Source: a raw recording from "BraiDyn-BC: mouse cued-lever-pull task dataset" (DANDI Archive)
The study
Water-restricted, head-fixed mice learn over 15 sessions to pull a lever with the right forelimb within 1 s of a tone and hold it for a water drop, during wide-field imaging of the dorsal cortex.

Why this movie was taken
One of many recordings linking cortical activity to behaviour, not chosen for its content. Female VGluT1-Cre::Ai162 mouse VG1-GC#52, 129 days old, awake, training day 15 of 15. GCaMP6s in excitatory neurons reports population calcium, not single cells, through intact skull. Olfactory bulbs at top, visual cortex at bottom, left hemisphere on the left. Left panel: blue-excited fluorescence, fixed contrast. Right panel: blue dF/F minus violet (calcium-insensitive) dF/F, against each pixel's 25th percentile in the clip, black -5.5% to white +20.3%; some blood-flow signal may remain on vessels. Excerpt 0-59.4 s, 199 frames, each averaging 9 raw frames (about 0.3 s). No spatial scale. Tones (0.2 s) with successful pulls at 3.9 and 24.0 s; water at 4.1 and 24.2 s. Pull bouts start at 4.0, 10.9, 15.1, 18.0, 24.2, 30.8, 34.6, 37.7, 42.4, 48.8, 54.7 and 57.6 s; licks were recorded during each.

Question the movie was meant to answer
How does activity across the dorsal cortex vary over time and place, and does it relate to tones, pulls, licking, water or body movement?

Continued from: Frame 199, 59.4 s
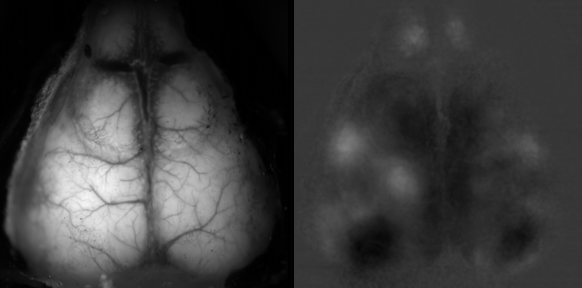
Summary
The dorsal cortex of this trained mouse alternates between widespread excitatory activity and deep lulls, each lasting from under a second to several seconds. GCaMP6s sums calcium over many neurons, so falls in firing look slower than they are. Surges accompany both rewarded pulls (4.0 and 24.2 s) and the unrewarded ones. In several cycles frontal, medial or posterior cortex rises first and limb and trunk somatosensory cortex follows, as limb feedback after motor drive would. This order is clearest at 24.3-25.8, 37.5-38.7 and 42.0-43.2 s. Spontaneous walking also begins with a cortex-wide rise and then settles into somatosensory areas (PMC10120783). Other starts differ: posterolateral areas lead at 48.6 s, and visual cortex flares just before the pull at 23.7, 41.7, 54.3 and 57.3 s. It also flares with no pull near (21.6, 32.7, 46.5 s), so it does not simply signal preparation. Limb cortex falls below 5% about 0.9-1.6 s after lever release in 11 of 12 bouts. Shutdowns are steep and often bilateral, but uneven: at 59.4 s a left face patch and left limb core persist while visual cortex dips on both sides.

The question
The movie answers it partly. Activity varies over time and place: compare the limb pattern at 38.7 s, the posterolateral pattern at 48.6 s and the near-silence at 57.0 s. Body movement is not visible, but the load sensor records it, and forelimb cortex follows it closely (r about 0.8 in 2 s means), right visual cortex only weakly (0.27). Cortex-wide activity follows load as closely in a rest recording of the same mouse, without tones or water (r 0.87), so neither is needed. Limb activity lasts longest after reward, but so do the lever and lick bouts. Licking occurs in every bout, and tone, pull and water fall within about 0.3 s in only two trials, so their contributions cannot be separated. Activity at 0.0, 14.1 and 46.5 s lacks a listed event.

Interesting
First, retrosplenial cortex stands out in some lulls (24.0, 37.5, 47.1 s), which could be a shift to an internally driven network between movements. Confidence is low: over the whole clip it rises and falls with limb cortex (r 0.57), and it is at or below reference in other lulls (17.7, 37.2, 41.1, 51.3, 57.0 s). Correlating the two areas with body video across sessions would test it.

Second, a left posterolateral patch and the right posterolateral rim recur around pulls (19.2, 43.5 and 48.6 s) but also at 0.0 and 10.5 s, before a pull. They may be whisker or higher visual cortex engaged by whisking or arousal. The recurrence is clear, the identity uncertain. Atlas registration, whisker tracking and passive whisker or visual stimulation would test it.

Third, not all dips are alike. In visual cortex (17.7, 47.4, 59.4 s) blue fluorescence itself falls by 4-9%, so withdrawn excitation or inhibition is likely. In limb cortex (24.0, 47.4, 54.3 s) blue is within about 3% of reference while the violet signal, estimated by subtracting the two panels, rises by 3-6%. That signal falls about 0.9 s after limb activity, as blood inflow would make it, so the later rise probably marks blood leaving, and subtraction then exaggerates the dip. Confidence is moderate, because violet was not shown directly. In mouse cortex, GFP without a calcium sensor can show changes comparable to activity signals (PMC12119086). GFP control mice, haemoglobin-sensitive reflectance and a fitted violet gain would separate these causes.

